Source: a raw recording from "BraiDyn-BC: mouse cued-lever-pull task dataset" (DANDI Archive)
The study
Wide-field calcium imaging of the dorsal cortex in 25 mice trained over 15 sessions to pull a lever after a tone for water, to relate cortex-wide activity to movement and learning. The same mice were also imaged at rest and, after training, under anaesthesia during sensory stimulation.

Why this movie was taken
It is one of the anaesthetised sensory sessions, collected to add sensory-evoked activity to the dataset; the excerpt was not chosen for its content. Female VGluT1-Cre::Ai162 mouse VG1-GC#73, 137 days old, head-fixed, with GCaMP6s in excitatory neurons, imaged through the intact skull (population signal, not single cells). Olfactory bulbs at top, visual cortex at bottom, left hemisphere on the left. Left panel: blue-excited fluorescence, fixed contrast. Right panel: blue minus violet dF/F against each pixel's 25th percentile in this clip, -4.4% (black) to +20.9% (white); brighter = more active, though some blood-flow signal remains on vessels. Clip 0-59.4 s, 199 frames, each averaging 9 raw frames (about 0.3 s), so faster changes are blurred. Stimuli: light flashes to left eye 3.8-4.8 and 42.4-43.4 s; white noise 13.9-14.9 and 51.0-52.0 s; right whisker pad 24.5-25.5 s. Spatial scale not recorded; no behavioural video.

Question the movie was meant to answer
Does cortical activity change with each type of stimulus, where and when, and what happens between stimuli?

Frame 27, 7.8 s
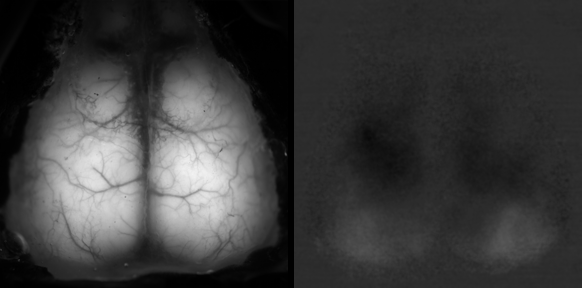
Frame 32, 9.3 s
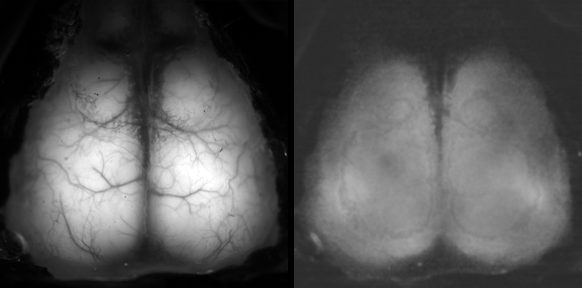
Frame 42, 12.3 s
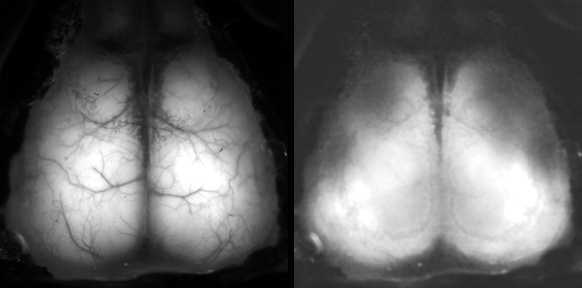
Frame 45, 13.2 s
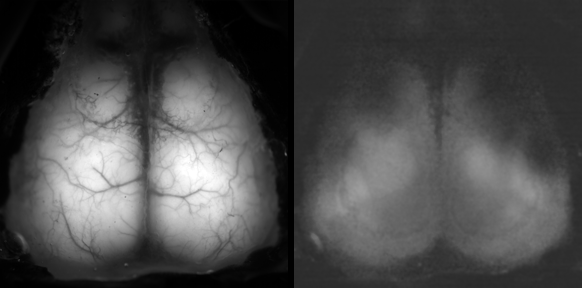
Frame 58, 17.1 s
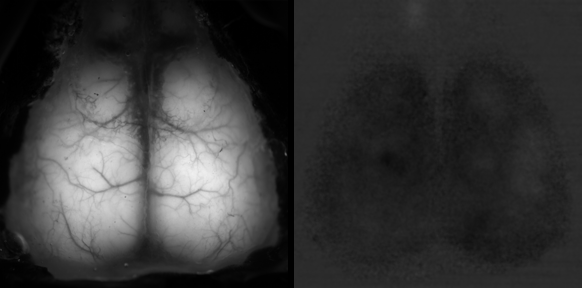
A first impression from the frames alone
Late activity after both flashes concentrates in the same narrow lateral visual strip. Frames: a nearly identical oblique strip is brightest at 4.8, 6.6 and 44.7 s, and its remnant outlasts other cortex at 7.8 s. At 44.1 s, by contrast, right visual activity is broad and extends medially, so the focus moves laterally within 0.6 s. Established knowledge: lateral V1, near its border with lateral visual areas, represents binocular space and is rich in callosal connections. Inference: a late phase centred there could explain why the first after-response became bilateral although only the left eye was flashed. Retinotopic position of the lamp is a simpler explanation for the strip itself.

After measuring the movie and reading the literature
Light flashes keep exciting one visual cortex spot
In one anaesthetised mouse, both light flashes to the left eye were followed by activity centred on the same small zone of right visual cortex, but that zone was already active in the first second, so it is probably where the lamp is represented and not a separate late stage.

What cannot be tested comes first. No retinotopic map, atlas border, moved lamp, callosal silencing or full-speed data is available, and no other movie has a flash. There are 2 flashes in 1 mouse.

A light flickered at the left eye of this anaesthetised mouse for one second, twice. The first reader saw an oblique right lateral strip late after both flashes and proposed a separate late phase that could recruit the other hemisphere.

The strip is real. Patterns match between the 2 flashes (r=0.91-0.93), appear in blue fluorescence alone without saturation and follow vessels weakly. None of 14 spontaneous activity peaks in the clip was centred there.

It is not specifically late. New activity already lies in the strip about 0.4-0.8 s after onset in 2 of 2 flashes, with overlaps of 0.68 and 0.60 against 0.065 by chance. Only flash 2 began in quiet cortex; there, strictly pre-flash baselines put 0.40-0.75 of the brightest pixels in the strip from 42.9 to 43.8 s. This replaces an earlier baseline that overlapped the flash.

Several measurements go against a simple single-locus reading. The early pattern matches the late one only moderately (r=0.21-0.52). The earliest bins of flash 2 include medial activity, some of it present before the flash. New activity at 44.4-44.7 s sits anterolateral to the early focus, so part of the reported shift is genuine. Spontaneous waves also rise anteriorly, so a global wave laid over the strip could explain it, but I cannot prove that. Flash 1 fell on a brain-wide event that had already begun.

Left cortex took part after both flashes. After flash 1 it reached 7.0 above global, beyond the spontaneous maximum of 3.1; after flash 2 only 1.8, which is ordinary. The route is untested.

My reading, about 65%: a fixed lamp drives its locus in right visual cortex, and a slow-wave-like event then re-excites it while spreading. Area identity, lamp position, triggering and callosal involvement are inferred. In the same mouse awake the zone can dominate without a flash, so it may be generally responsive.

Fixed contrast and per-pixel baselines cannot create the focus, because frame differences show it. Averaging to 0.3 s could hide faster movement, and the excerpt limits the count to 2.

The source reports right VISp activity in averaged maps. The nearest paper opened, PMC9722264, already shows flash-evoked spreading waves in the slow-wave state; PMC4537103 shows late V1 reactivation awake. What remains is a small descriptive detail: in 2 of 2 flashes early and late activity share one crest. Averaging all flashes at 30 Hz on the atlas would settle the late shift.

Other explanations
1. A distinct late phase, centred on a lateral or callosal border and driving the left side, about 15% (raised). For: new activity at 44.4-44.7 s moves anterolaterally, contrast sharpens, left lags right at 5.4-6.0 s and the left focus (x about 67) is lateral to the mirror of the right one (x about 83, midline 146). Against: strip already in early new activity in 2 of 2 flashes; spontaneous waves also rise anteriorly; no border or silencing.
2. Light reaching the right eye, or ipsilateral retinal input, for the left signal only, about 10%. Against: left cortex at -2.0 to -3.1% at 42.9-43.8 s.
3. Generally responsive or high-gain zone, about 10%. For: awake prominence, gain map r=0.47 with strip. Against: spontaneous gain 1.08 vs 0.99 medial, flash ratio 1.47; 0 of 14 spontaneous peaks there.
4. Haemodynamics, vessels or processing, about 3%. Against: blue-only agreement r=0.90-0.99; high-pass vessel r=0.08-0.18. Violet alone could not be examined.
5. Slow calcium decay: likely explains much of the 7.8 s remnant, not the renewed rise.
The figures concern different parts of the finding and need not sum to 100%.

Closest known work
Nearest: PMC9722264 (opened, passages). LED flash to the left eye in anaesthetised mice, wide-field calcium imaging: in the slow-wave state flashes evoke spreading waves, variable with preceding spontaneous waves. Same: flash, preparation, spread, state dependence. Differs: 10 ms flash, no strip analysis in the passages read. What is left as new is only that in 2 of 2 flashes the later event has the same local crest as the early one.
PMC4537103 (opened, passages): early (0-0.3 s) and late (0.4-2 s) V1 responses to a flash, awake mice, full-field gratings.
PMC5429040 (opened, passages): late V1 response lasting seconds, awake.
PMC4144898 (opened, passages): the opposite hemisphere amplifies ipsilateral-eye responses through the binocular zone, without a lateral-border-specific effect.
PMC5550430 (opened, passages): epileptic V1 activity follows homotopic connections; different phenomenon.
PMC7171107 (abstract only): callosal activation alone was not sufficient to drive evoked responses.

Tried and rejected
Rejected: saturation and violet-subtraction artefact; vessel imprint (weak); static gain as full cause; left response confined to flash 1.
Revised: I first concluded that medial-to-lateral travel disappears after baseline subtraction. That baseline overlapped the flash; with strictly pre-flash frames the strip result stands, but the increments show a real anterolateral shift at 44.4-44.7 s.
Uninformative: row-profile FWHM, 62-65 px early and about 100 px late: the late response is broader, with the strip a crest on it, so 'narrow' is overstated.
Artefacts of processing: the clip-wide 25th-percentile baseline sets dark levels and cannot create a moving focus, since differences between frames show it; 0.3 s binning could hide an earlier or faster shift; the clip holds 2 flashes of a longer session, so excerpting limits N. It is a direct camera view, not a depth projection, but light scatter through bone blurs borders.
Searches found no report of this strip.

